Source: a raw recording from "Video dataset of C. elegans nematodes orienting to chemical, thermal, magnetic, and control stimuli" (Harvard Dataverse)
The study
The authors film groups of wild-type C. elegans on agar in chemical, thermal, magnetic or control conditions and track their centroids to compare behavioural strategies.

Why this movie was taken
It is one of several repeats of a magnetotaxis control in which coils cancel the Earth's magnetic field in the arena. Nominally 20-30 day-1 adult N2 worms are placed together, in a droplet, at the centre of a 10 cm agar square; they can crawl away only once it is absorbed, at an unrecorded time. Single greyscale USB-microscope view without markers; worms are small bright curves that merge when clumped and may leave or re-enter. Only the central ~36 mm is seen (~56 µm/pixel, inferred). 360 frames, 5 s apart, 0 to 29 min 55 s (inferred; no printed clock). Body undulations are not resolved. The assay was randomly rotated. Background subtraction and dimming of static features also dim worms that stay put and leave dark halos around clumps. The fixed dark cross, dark spot and faint ring are taken to be plate features, reflections or pen marks of unknown meaning.

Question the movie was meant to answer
With the magnetic field cancelled, do worms leave the release point, when, how far, and in any preferred direction?

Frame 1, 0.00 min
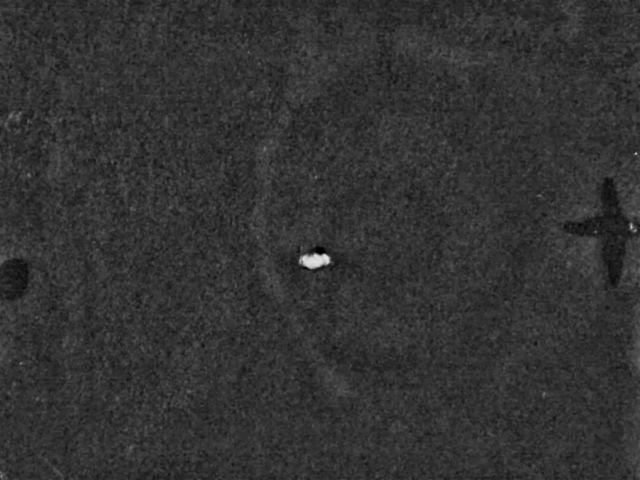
The system is a small crowd of day-1 adult *C. elegans*, each about 1 mm long, released together on agar. A worm crawls by passing dorsoventral bends along its body: motor neurons contract the body-wall muscle on one side while relaxing the other, and the surface grips the body so that each bend pushes it forward. In liquid the same circuit produces faster thrashing with little net travel, and surface tension holds worms inside a drop. In other work, worms taken off food first search locally, with frequent reversals and sharp turns, then suppress turning and make longer runs. Sensory neurons can bias those turns into taxis; AFD has been proposed to detect magnetic fields, though that claim is disputed. With the field cancelled, the experiment asks what dispersal looks like without that cue.

At present the worms have not dispersed. They form one compact, merged mass roughly 2 mm wide, only about two body lengths, so individuals cannot be counted, and no clear worm lies on the surrounding agar. This fits animals still confined by the droplet, but worms just freed and still entangled would look similar. One frame cannot show whether they are moving, and no heading can be read yet.

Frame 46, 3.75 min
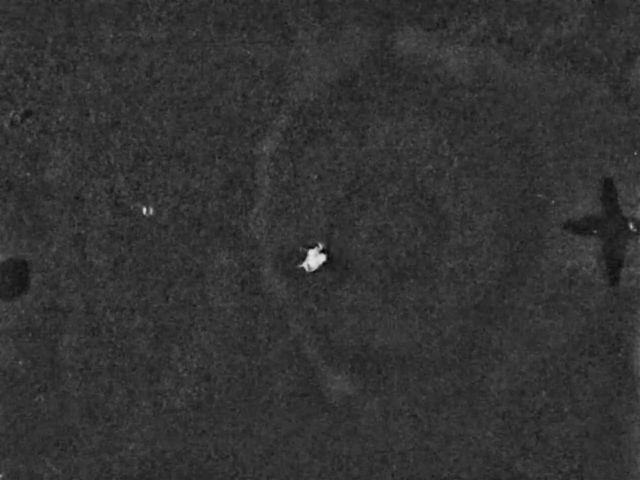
The worms in the clump are alive and moving but still not dispersing. The mass changes outline repeatedly, from oval to rounded to tilted, while its centre stays put. Thin projections, probably heads or tails, push out of it, including a long one at 1.25 min that was gone by 1.83 min. Bending that produces no net travel is what a droplet's surface tension would impose, so confinement now looks likelier, although freed worms tangled together could do much the same.

A separate animal is crawling freely. It appears at the edge of view around 2.5 min, about 17 mm from the clump, moves in to about 14 mm, then makes little headway and briefly steps back between 3.0 and 3.4 min. In the last 20 s it advances about 4 mm, roughly 0.2 mm/s, a brisk crawl. This mix of pause, backstep and run is ordinary search on open agar. Its paired spots fit parts of one body, though two small worms cannot be excluded. It was not seen leaving the clump, so it may be an earlier escapee or a stray. Its path toward the others, still about 10 mm away, cannot by itself show attraction or a preferred heading.

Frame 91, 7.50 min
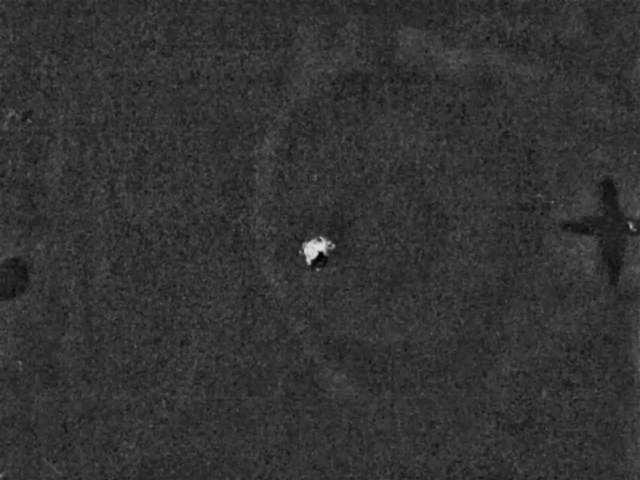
The stray animal has joined the group, and worms in the group now make short excursions, but sustained dispersal has not begun. From 3.75 min the stray crawls in at up to 0.3-0.4 mm/s, doubles back about 1 mm near 4.1-4.2 min, then swings round one flank and merges with the mass at about 4.75 min. It had no film or contact linking it to the others across that distance, so it came in by crawling; chance or cues from the group could each explain the meeting.

Worms repeatedly extend from the clump in different directions, including one thin projection about a body length long at 6.25 min. At 6.67 min two bodies come free; by 6.83 min, one lies on open agar about 3 mm from the group and a fainter one just outside it. Five seconds later the farther one is no longer seen alone. It most likely turned back, at the fast end of crawling, since an outward crawl would not have carried it out of view, though dimming cannot be excluded. The nearer one rejoins within about 10 s. Such short excursions suggest the droplet is thinning or absorbed, weakening the earlier case for confinement; entanglement or frequent reversals could now be what holds worms here.

The dark gap beside the remaining mass probably marks where long-stationary bodies have just moved away. No directional preference is evident.

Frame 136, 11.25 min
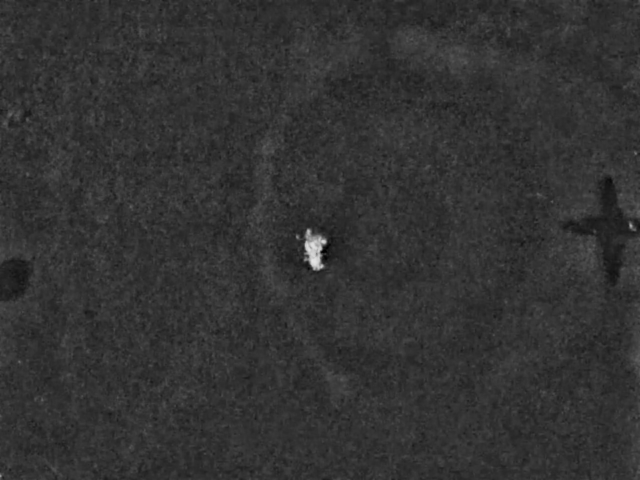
The worms are still active but the group is not breaking up, so the loosening I described earlier has not progressed to dispersal. The group stays in place while its outline is remade: compact at 8.17 min, drawn into several arms by 8.75 min, notched by 10.00 min, and now elongated to about 2.4 mm. The arms, probably one or a few bodies each, point in different directions and do not persist, so no shared heading emerges. A small spot just off one end is probably a head or tail, or one worm starting to separate; none lies on open agar at any point in this interval.

These star-like and elongated outlines argue against a rounded drop enclosing all the worms. A thin residual water film could still hold them, since surface tension of the water around worms acts as an attractive force between them in models of worm groups [PMC12665682]; entanglement and frequent reversals remain alternatives. Active social clumping seems less likely, because N2 carries a laboratory-derived *npr-1* allele associated with solitary behaviour [PMC6224195].

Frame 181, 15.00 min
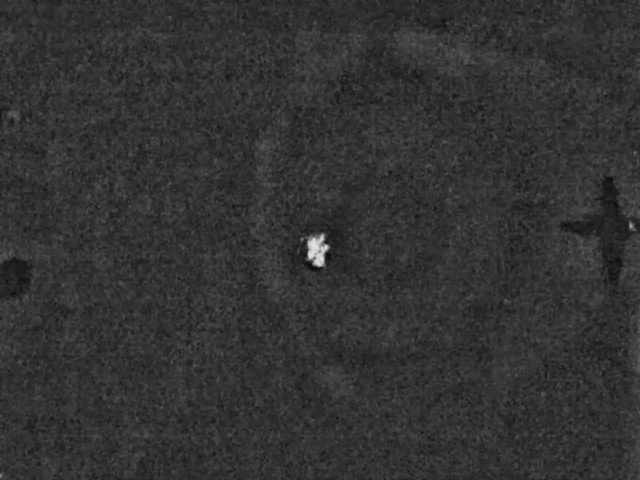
Dispersal has begun as a trickle: single worms now leave the group and keep going, while most stay behind. Two arms stretch from the clump at 11.83 min, and at 11.92 min one tip comes free. That worm crawls out to about 5 mm, wavers between 5 and 8 mm for about a minute, then runs straight at roughly 0.24 mm/s and leaves view about 14 mm out at 13.50 min. Hesitation followed by a steady run fits the switch from turning-rich local search to suppressed turning.

A second worm leaves at about 13.67 min, roughly at right angles to the first. It hardly hesitates: it is 4.4 mm out at 13.75 min, about 13 mm at 14.33 min, and reaches the edge of view at over 19 mm by 14.9 min, at 0.2-0.3 mm/s. Its path can be followed throughout, so this is one animal making a sustained fast run.

These exits show that some worms can escape any remaining water film; those deeper in may still be held by capillarity or entanglement. One short body beside the clump at 14.17 min is soon no longer separate and probably rejoined. Two departures cannot establish a preferred direction.

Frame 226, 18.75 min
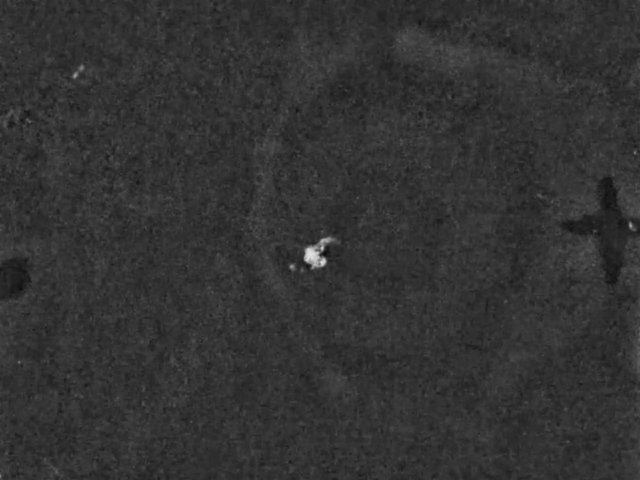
The trickle continues: one more worm leaves and makes a long trip, while most stay and keep probing outward. A small worm stands about 1.5 mm off the clump at 15.67 min and about 3 mm at 16.00 min, but is back by 16.50 min. The one that succeeds comes off the other side at about 16.4 min. It curves round the group at 6-7 mm, at roughly 0.25 mm/s, until it is on a different side, then makes almost no headway near 8 mm from about 17.2 to 17.7 min. It next runs out to nearly 17 mm by 18.5 min and bends along an arc at that distance. A long run broken by a half-minute of pausing or small reorientations is what search off food looks like; the side it ends on owes as much to that curve as to any intended heading.

Other exits stall. The arm at 16.84 min is over two body lengths long, so probably several worms in a chain, yet it is gone by 17.50 min. The animal detached at 18.17 min rejoins within about 15 s. Short bodies now lie on the opposite side. Reversals or capillary pull could explain these returns; no shared direction emerges.

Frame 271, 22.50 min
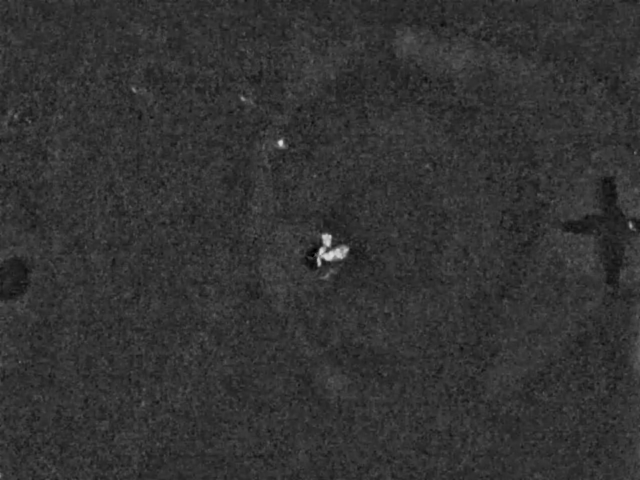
More worms are now free at once, but the group still sheds only one or two animals at a time. The long runner of my last note slows near 15 mm at about 19.2-19.7 min, then turns round and comes back to within about 10 mm by 20.75 min. A second worm leaves at about 19.75 min, runs at roughly 0.3 mm/s to nearly 18 mm, turns there, and leaves view by 21.5 min.

The clump stretches into a chain almost 4 mm long at 20.67 min, and by 21.1 min its tip has come apart, freeing two worms on the opposite side. One reaches 7 mm, then curves round in a wide arc at about 0.2 mm/s until it is among the earlier escapees by 22.0 min. The other circles the group at 2-3 mm and is back against it by about 21.8 min. The clump is now split into lobes. Capillary pull or entanglement may draw extending bodies back, but both these paths cross open agar and so are steering by the worms themselves.

Three animals, about 7, 10 and 14 mm out, share one broad sector. They did not get there by a common heading: one left on the opposite side and curved round, one turned back from far out, and one came in from the edge at about 22.1 min. Wandering, or something that holds worms in that sector, could each produce the overlap.

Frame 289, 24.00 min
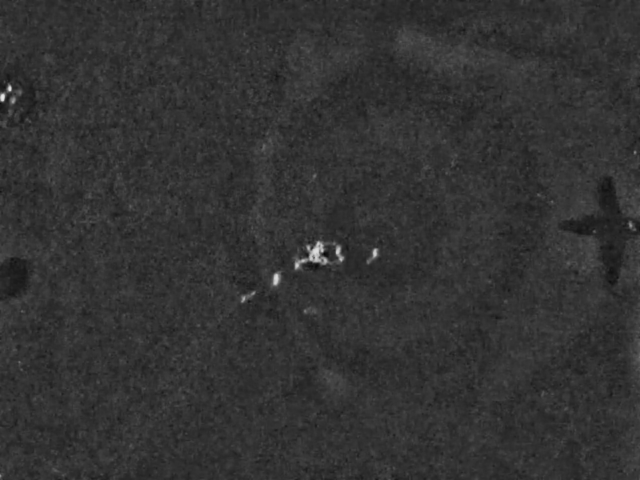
The group is now breaking up, so my last statement that it sheds only one or two animals at a time no longer holds. From 23.25 min its arms lengthen and begin to come free: one animal is about 2 mm out at 23.50 min and just over 3 mm at 23.75 min, then stops there, faint but still in place at 24.00 min. By then at least three more lie about 2.5 to 4.5 mm from the centre. The remaining mass has opened into looped, partly distinct bodies around a gap. Such loosening would follow if the last water film were drying and capillary pull weakening; each exit may also reduce entanglement.

Two new leavers lie in line on one side, one is on the opposite side, and the stalled one is between. This spread weakens the hint of a shared sector, though it is too early to read final headings.

The earlier escapees part company. One leaves view at about 23.1 min, one swings round to a new side at about 10 mm, and one sweeps outward from about 11 to more than 19 mm. That last animal makes the bright spots now at the edge of view, so worms from the trickle are still being lost from the arena centre.

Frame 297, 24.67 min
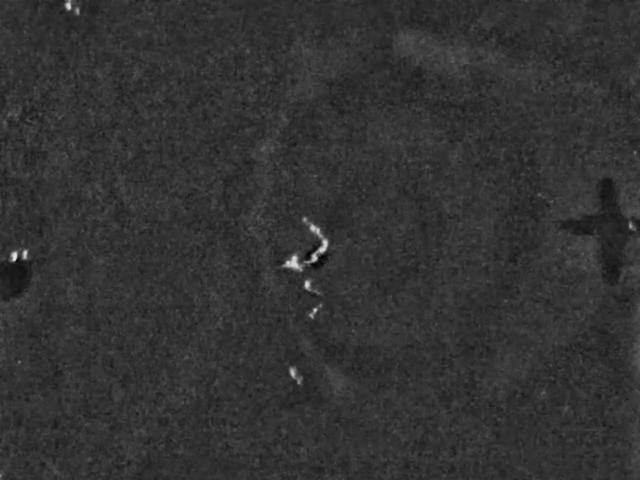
The break-up is slower than I implied: the loosened worms are turning back or sideways instead of running straight out. One leaver that had reached about 6 mm swings roughly 100° and crosses below the group, ending about 7 mm out at near 0.2 mm/s. The worm on the opposite side probably turns on open agar and comes back to within about a body length of the mass, and the second leaver probably rejoins it. Capillary pull cannot reach across millimetres, so these turns more likely reflect the reorientations of local search, although social or chemical cues are not excluded. A fourth animal barely shifts, supporting a pause.

The mass opens into a crescent about 3.5 mm long, probably several worms linked end to end, beside a smaller lobe, so contact forces or entanglement may still hold these.

Paired spots moving near the edge are probably worms, and another pair appears at a different edge. With headings reversing within seconds, no shared direction is evident.

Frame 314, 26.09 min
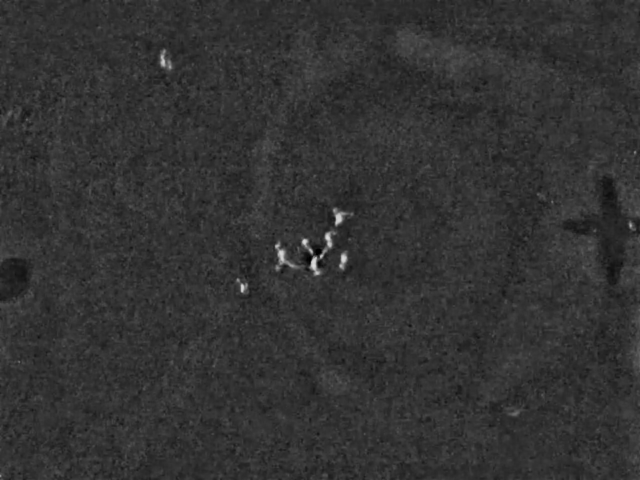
The group is loosening from within, though it has not emptied. By 26.09 min the merged mass has opened into a branched chain of partly distinct bodies about 4 mm across, with one animal separate beside it and another just off an arm's tip. Less overlap should weaken both entanglement and any film-mediated pull, but contact still matters: the two worms below the group at 24.67 min are no longer separate by 25.17 min, so they probably rejoined.

The freed worms show mixed behaviour. One leaves, curves out to about 7 mm at roughly 0.15-0.25 mm/s, then by 25.84 min heads back and is now about 4 mm away. That return fits a reversal or sharp turn in local search. Another circles at about 9-10 mm, slows near 25.5 min, then runs out to about 14 mm, as expected when turning is suppressed. A third, farther out, probably entered from the edge and turns again. These opposed paths show no common heading.

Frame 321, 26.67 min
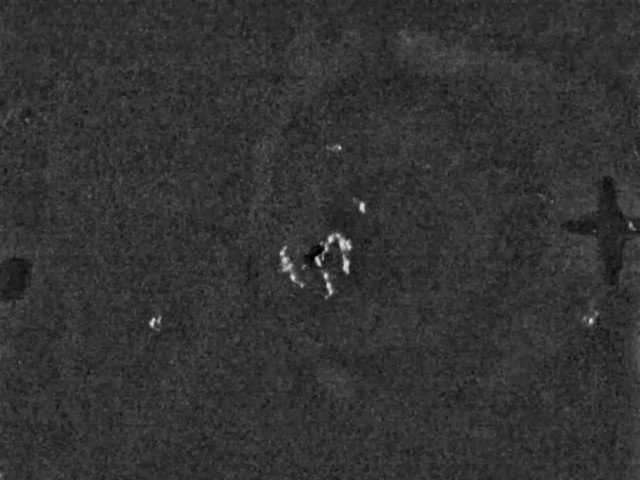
The group has split into separate pieces rather than one branched mass. The worms on one flank lost their visible link to the core by 26.34 min and now form their own chain, while others form an arch and a short line, with a gap where bodies had long sat. Separated pieces cannot be held by entanglement with the core, yet most remain within about 4 mm, so frequent turning now explains the lingering better, although local water films may still join touching worms.

Two animals at the tip of one arm come apart by 26.25 min: one runs out to about 6 mm at roughly 0.13 mm/s, then slows, while the other stops near 4 mm. Another makes a short arc away from the opposite flank and probably rejoins.

The worm returning at 26.09 min appears to turn again, ending nearly 10 mm out at about 0.2 mm/s. One distant runner leaves the view; another, at 14-16 mm, travels mostly sideways. The exits still share no heading.

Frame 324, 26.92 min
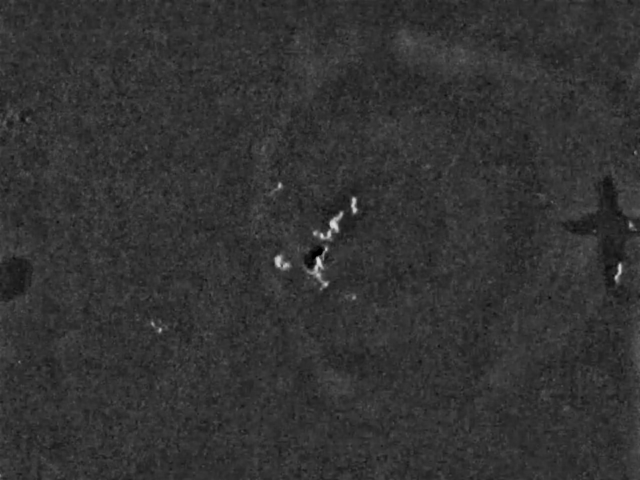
The group's pieces are drifting apart, although their worms still turn back often. The arch draws together, then unfolds into a broken line reaching about 2.7 mm from the core. The flank chain bunches up; a thin link reaches from it toward the core at 26.75-26.84 min but is gone by 26.92 min. Contact therefore forms and breaks within seconds, so any remaining water film holds worms only weakly.

The worm paused near 4 mm advances about 1 mm, then shifts back by a similar amount in 5 s. The one nearly 10 mm out also doubles back. These are probably reversals: in other work, command interneurons such as AVA switch the motor circuit from forward to backward crawling. The worm at 6 mm instead resumes moving and arcs inward to about 4.3 mm at roughly 0.26 mm/s, while the distant one runs about 3 mm, mostly sideways. A worm detaches below the core, but a later 2 mm jump makes its identity uncertain. Headings remain mixed.

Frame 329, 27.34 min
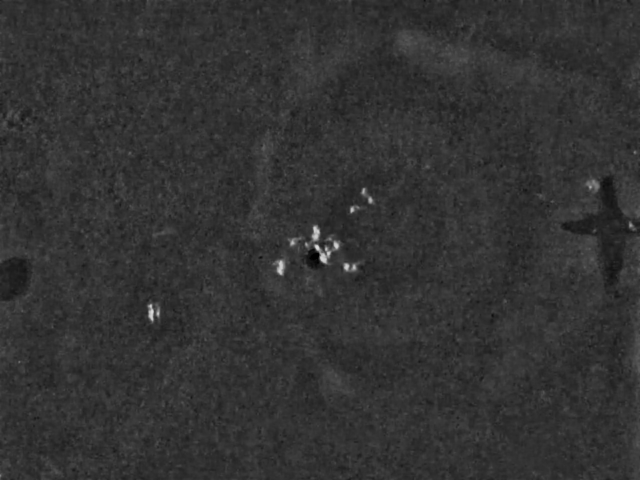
The core has loosened into mostly separate bodies, but most still mill about near the release point, so the drift apart in my last note was not sustained. The outermost worm of the broken line folds back by 27.00 min, then one extends again. By 27.34 min, several worms surround the old gap in loose contact. A thin arm from the core becomes one or two detached bodies about 2 mm out, while the flank chain stays together, perhaps still joined by water.

The worm seen below the core sweeps around the group at about 4-4.5 mm, reaching roughly 0.3-0.4 mm/s. This smooth arc makes the earlier 2 mm jump plausible for one animal. Curved forward crawling would produce such an arc, from a sustained steering bias or cues from the group.

The worm at 4.4 mm probably runs out to nearly 9 mm. The body or bodies near 9-10 mm barely advance, perhaps turning, while the distant runner continues mostly sideways. No common heading emerges.

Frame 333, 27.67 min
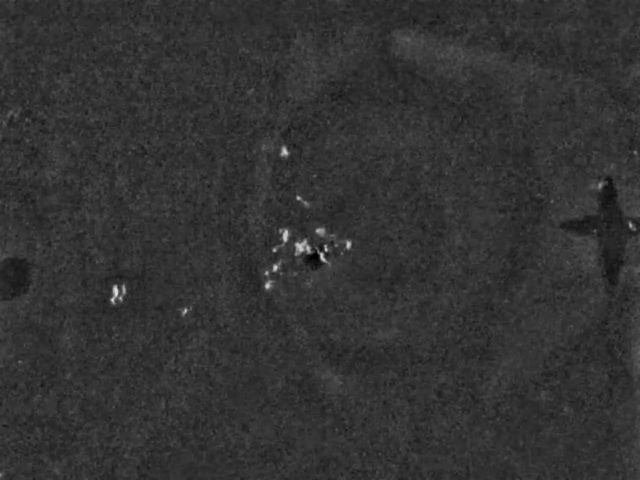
The release group is thinning further as the flank chain, held together until now, comes apart. It stretches, bunches into a small loop by 27.59 min, then separates into at least three bodies up to about 3 mm from the core, so any water film joining them was probably too weak to hold. Other worms still return: a body 2 mm out links back to the core, and another that appears below it is no longer separate by 27.59 min.

The worm sweeping around the group continues its arc from about 4 to 6 mm at roughly 0.3 mm/s, and its neighbour probably pauses, then follows a shorter path in the same sense. Farther out, one animal travels 4-5 mm to about 11 mm, also bending round the release point in that sense. Left-right asymmetry in body bending can curve tracks, but bias depends partly on which side a worm lies on, so with three animals over 20 s this could be chance. It is not a shared heading.

A fourth animal does not join in: it comes almost straight inward, from nearly 10 to 8 mm. The most distant one stalls near 17 mm. Turning inward, circling and stalling together suggest worms in different phases of search rather than one common response.

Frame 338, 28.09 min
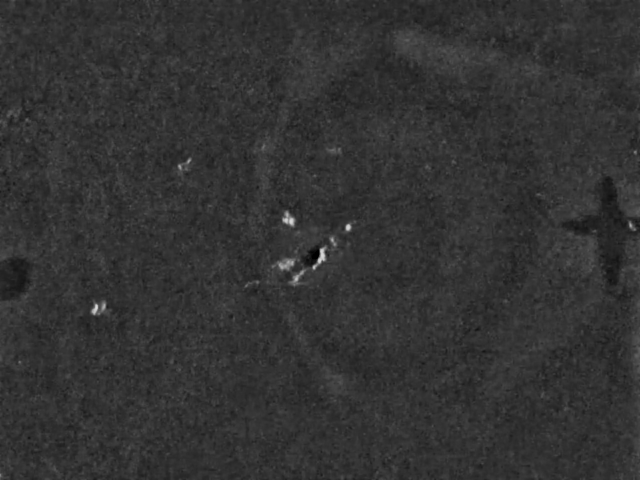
The thinning in my last note has partly reversed: the flank chain's worms shift back toward the core after one sat about 4 mm out, and by 28.09 min most bodies form a broken line about 4.5 mm long. One or more worms have separated to about 2.4 mm on another side, while a worm below the core at 27.75-27.84 min probably rejoined. The line's two ends point opposite ways, so it is not a common heading.

The shared circling also breaks down. One worm from the former sweeping pair probably runs out to nearly 9 mm, at about 0.2-0.4 mm/s, but its neighbour curves the opposite way at 5-6 mm. That weakens a common turning bias, though the two could have been swapped. Another animal travels almost straight inward from 8 to 4 mm at about 0.16 mm/s. Local search could produce this by chance; attraction to chemical traces of the group cannot be excluded. The farthest reaches about 13.5 mm, then backs about 1 mm, probably a reversal.

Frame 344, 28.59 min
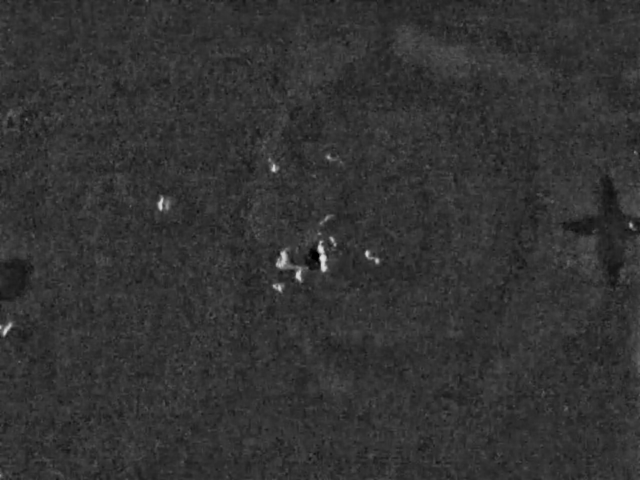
Worms are again leaving the group, in three different directions. The line seen at 28.09 min folds up within about 10 s, then one animal crawls off the core's far flank to just over 3 mm, at roughly 0.15 mm/s before slowing. From 28.42 min another, probably from the pair that had separated, runs out to about 5.5 mm at 0.2 mm/s. A third loiters 2-3 mm out, and the remaining bodies form two clusters with a thin body or bodies reaching between them, so contact is still being remade.

The farthest worm's backing was brief: it resumes outward travel from about 12.5 to nearly 18 mm, averaging 0.18 mm/s, and reaches the edge of view. A short reversal followed by a sustained run fits suppressed turning. By contrast, the worm near 5-6 mm shifts sideways about 1.5 mm and then doubles back, and the one near 9 mm only drifts sideways. Running and local search thus coexist, perhaps because worms escaped at different times. No common heading emerges.

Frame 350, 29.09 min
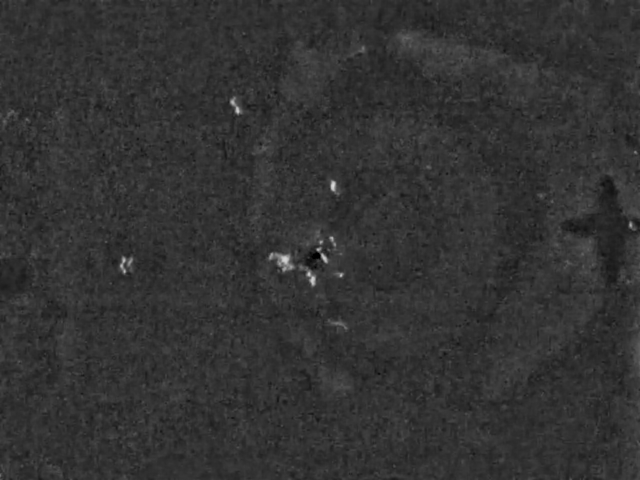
Two worms that had been lingering on open agar now switch to sustained outward travel, while most of the group still mills at the release point. Both start about 5.5-6 mm out. One crawls at roughly 0.3 mm/s along a gentle curve to about 12 mm. The other moves sideways, then veers outward to nearly 10 mm at about 0.2 mm/s. Its probable path crosses the first worm's recent route without following it, so trail-following is unlikely here. These runs fit the change from local search to suppressed turning, though 30 s cannot prove a lasting change in state.

Near the core, another worm runs out to about 4 mm on the opposite side, and its neighbour probably rejoins. The animal that had stalled just over 3 mm out on the far flank sweeps round the group at about 3 mm and then out to about 4 mm, so stalled worms resume travel without first going back. The body or bodies near 10 mm travel sideways, pause, then move again. The farthest runner leaves view. The core's upright row separates while the flank worms bunch together. Headings still diverge.

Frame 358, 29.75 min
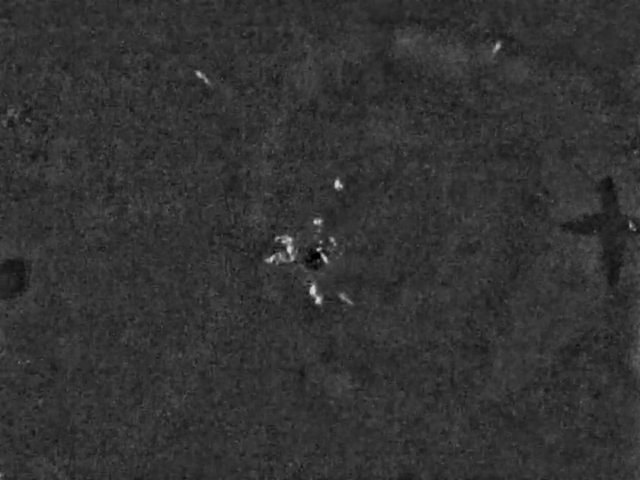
The outward runs in my last note have not lasted, and worms are again turning back toward the release point. The animal nearly 10 mm out reaches about 12 mm by 29.34 min at roughly 0.2 mm/s, then travels sideways. Another comes in from nearly 11 to about 5 mm at 0.2 mm/s and probably joins the flank cluster by 29.67 min. A third runs out to just over 5 mm, then returns to under 3 mm. Turning in local search could produce these returns, though cues from the group remain possible. The animal near 16 mm is probably the earlier 12 mm runner, which skirts the edge of view and is only faintly seen between.

The flank cluster opens into a loop and closes again, while one or more bodies detach on two other sides about 2-2.5 mm out. A few core bodies hold the same position throughout. Those places were bare agar or moving bodies earlier, so these are probably worms that have stopped there rather than fixed residue; not all the crowding is milling, and some animals may be resting or inactive.

As filming nears its end, most visible worms remain within 5 mm, with no shared direction evident.

